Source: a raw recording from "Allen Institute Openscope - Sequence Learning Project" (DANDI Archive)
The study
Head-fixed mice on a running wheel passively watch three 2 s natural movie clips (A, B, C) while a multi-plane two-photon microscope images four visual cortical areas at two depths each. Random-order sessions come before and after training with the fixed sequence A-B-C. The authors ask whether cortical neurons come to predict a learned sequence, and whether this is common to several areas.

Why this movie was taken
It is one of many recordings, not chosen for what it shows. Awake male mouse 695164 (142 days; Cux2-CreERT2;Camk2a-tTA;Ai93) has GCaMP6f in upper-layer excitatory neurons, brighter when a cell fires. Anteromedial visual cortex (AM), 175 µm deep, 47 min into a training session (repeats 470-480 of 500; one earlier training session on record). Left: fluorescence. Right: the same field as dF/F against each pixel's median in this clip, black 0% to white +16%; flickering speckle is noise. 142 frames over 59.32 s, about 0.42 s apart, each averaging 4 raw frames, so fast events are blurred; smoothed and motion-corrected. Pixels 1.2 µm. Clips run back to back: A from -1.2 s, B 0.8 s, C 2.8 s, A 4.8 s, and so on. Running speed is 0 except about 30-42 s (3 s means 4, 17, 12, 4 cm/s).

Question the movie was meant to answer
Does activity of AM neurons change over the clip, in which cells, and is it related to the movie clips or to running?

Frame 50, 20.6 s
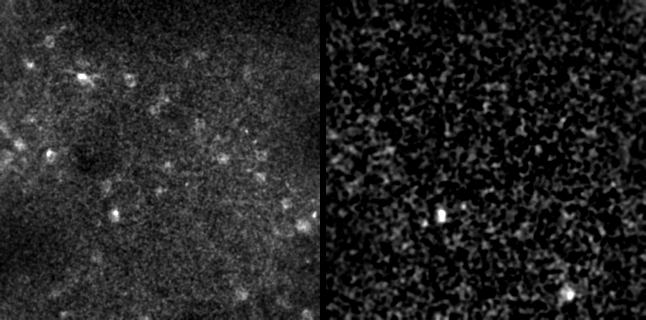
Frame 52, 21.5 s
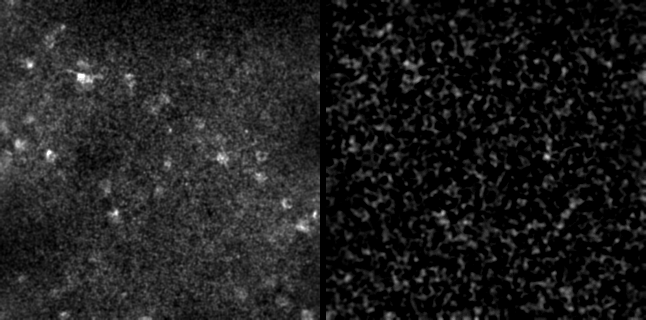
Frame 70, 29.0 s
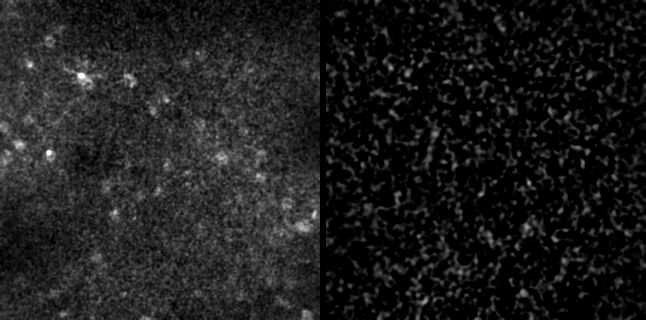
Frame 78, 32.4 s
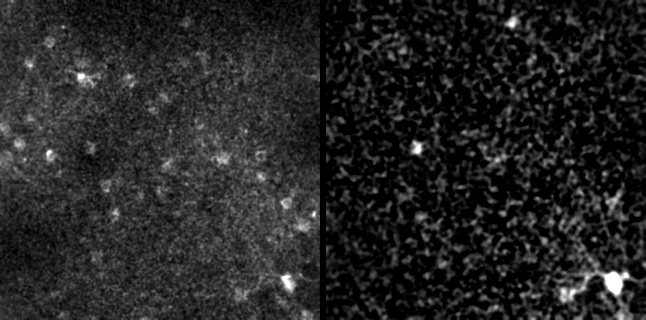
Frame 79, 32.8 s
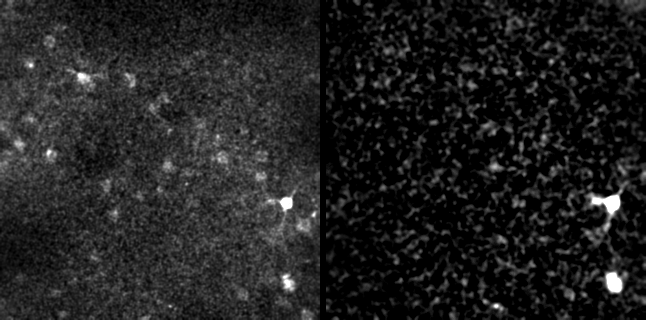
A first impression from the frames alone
The same three separated neurons appear active together at two A-to-B changes 36 s apart, both at rest. Seen: at 18.5 s, 0.3 s before B, weak patches lie over the left-of-dark soma and the central soma. At 19.4 s the central and lower-right somata are bright. At 53.0-54.7 s the left-of-dark soma, lower-right soma and central soma become active in late A. My notes missed the 18.5 s patches and treated these as separate events. The left-edge cell was faint or weak at both changes. Inference: a small co-active assembly may recur, perhaps competing with the usual left-edge response. Two occurrences and weak signals at 18.5 s allow chance, and the firing order differs.

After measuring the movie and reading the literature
Three neurons coincide twice; chance not excluded
Three well-separated nerve cells in a mouse's visual cortex lit up within about two seconds of each other on two occasions in one minute while the animal sat still, but with about twenty active cells to choose from, two such coincidences cannot be told apart from luck or shared ups and downs in activity.

The test that would settle this, co-activity across all 500 repeats with the three cells named beforehand, could not be run; the clip holds 10. Within it, the observation is right and its meaning is open.

Three scattered neurons of anteromedial cortex were active together in 2 of 10 movie cycles, both at rest. At 18.5-19.8 s the cell left of the dark patch brightens weakly (z 4.5), then the central cell (z 11) and the lower-right cell (z 19). At 53.0-54.7 s the left cell fires strongly (z 14.5), then the lower-right cell (z 10) and, weakly, the central cell (z 4.9). The doubtful 18.5 s signal matches the left cell's footprint from the other event (r 0.74). Motion is at most 0.2 px and the cells lie 137-282 µm apart, so movement or a shared dendrite is unlikely. Frame averaging blurs order but cannot create these signals; a short excerpt searched by eye can make coincidences look like a pattern.

Named in advance, this triplet would be unusual (p 0.002-0.03). But 20 sites were active at rest, offering 1,140 triplets. Shuffles contain at least one repeating triplet in 6%, 31% and 88% of runs for windows of 3, 5 and 7 frames, and in 12%, 14% and 39% with stimulus phase kept. At z>5 none repeats. Each event has one weak member, the order changes, and the lower-right and left cells each fire without the others.

Some measurements go against pure chance. Before a doubtful site near the lower-right cell was removed, two triplets repeated (P 0.008 and 0.032 with phase kept in the two narrower windows). After removal, repeated pairs are still in excess with phase kept (6 against 2.9, P 0.010) though not with free shifts (P 0.23). In this mouse's two running sessions repeating triplets also exceed chance (P 0.01-0.06), but not significantly in two resting movies of other mice. Shared gain or state would fit; it was not tested.

Competition with the left-edge cell fails: that cell was equally weak at 42.9 s when none of the three fired (p 0.067). In 2 of 2 other sessions of this field the triplet is absent, but the left cell is silent there, so this is no test.

Shared, unreliable episodes in V1 movie responses (PMC8397750) and recurring or single-session layer 2/3 ensembles (PMC8376248) are already described. No paper from this dataset was found. Nothing new is established here; an intermittent late-A assembly merely remains possible.

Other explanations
1. Common late-A drive in all three cells plus shared gain, about 15% on its own. For: both events fall near the same phase; LR at 24.4 s is also late A; phase-kept pair excess. Against: L and C are silent on 8 of 10 cycles near B onset, and L also fires in C.
2. Recurrent small assembly, about 12%. For: fixed-triplet p 0.002-0.03; 3-frame window 6% after allowing for the search. Against: order changes, LR fires without the others, L fires without the others, one weak member in each of 2 events, no repeat at z>5.
3. Assembly competing with the left-edge cell, under 2%. For: edge mean 3.5 against 7.7, exact p 0.067 over 45 choices. Against: equally weak at 42.9 s without the triplet; the cell lies on the cropped border.
4. Artefact, under 3%. Shifts are 0.2 px or less, footprints are compact, cells are 137-282 µm apart. Projection: single plane, none used. Averaging of 4 raw frames blurs order within 0.42 s and could merge near events but cannot create somatic signals. Excerpting matters most: 10 of 500 repeats, with events chosen by eye, can make a coincidence look like a pattern. dF/F is against each clip's median, which cannot synchronise distant cells.
5. Arousal or small movement not shown by the wheel: untestable, no pupil or face data. Onsets cluster mildly (6 in 18-21 s, 4 in 54-57 s).

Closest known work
Nearest: PMC8376248 (opened, passages): layer 2/3 visual cortex ensembles in awake mice free to run, defined by coactivity beyond circular-shift surrogates, some stable and some confined to one session. Same: repeated coactivity of scattered upper-layer cells. Differs: gratings or blank screen and far more data; the area is given only as visual cortex in the passages read; no movie sequence. Left as new: nothing established; only the setting (AM, trained movie sequence) is different.
PMC8397750 (opened, passages): V1 responses to a repeated natural movie are sparse episodes, largely stochastic across trials, with co-activated neurons in components whose gain varies by trial. Differs: V1, 30 s clip, no sequence learning.
PMC10849505 (opened, passages): ABCD sequence training in V1 layer 2/3, sparser and less correlated responses after training. Differs: V1, a different sequence task; no repeated triplets in the passages read.
PMC9197391, PMC11015011, PMC4338011, PMC12614811: search results only, not opened.

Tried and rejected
A triplet search including the running bout gave 8-19 repeating triplets, nearly all of cells active during the run, so it was redone at rest. Dropping the doubtful site near LR was decided after seeing it in a triplet; results with it are reported too. In the phase-kept shuffle the blanked running period moves with each trace, so its P values are approximate. Competition with the left-edge cell was rejected. Recurrence in other sessions of this mouse had no power.
Side note, not pursued: the edge cell peaks about 2 s after A onset here but 0-1.3 s after A onset in 2 of 2 other sessions. Session-dependent timing, running, or an offset in the event labels could explain it; if labels are offset, 'A-to-B change' is the wrong name.

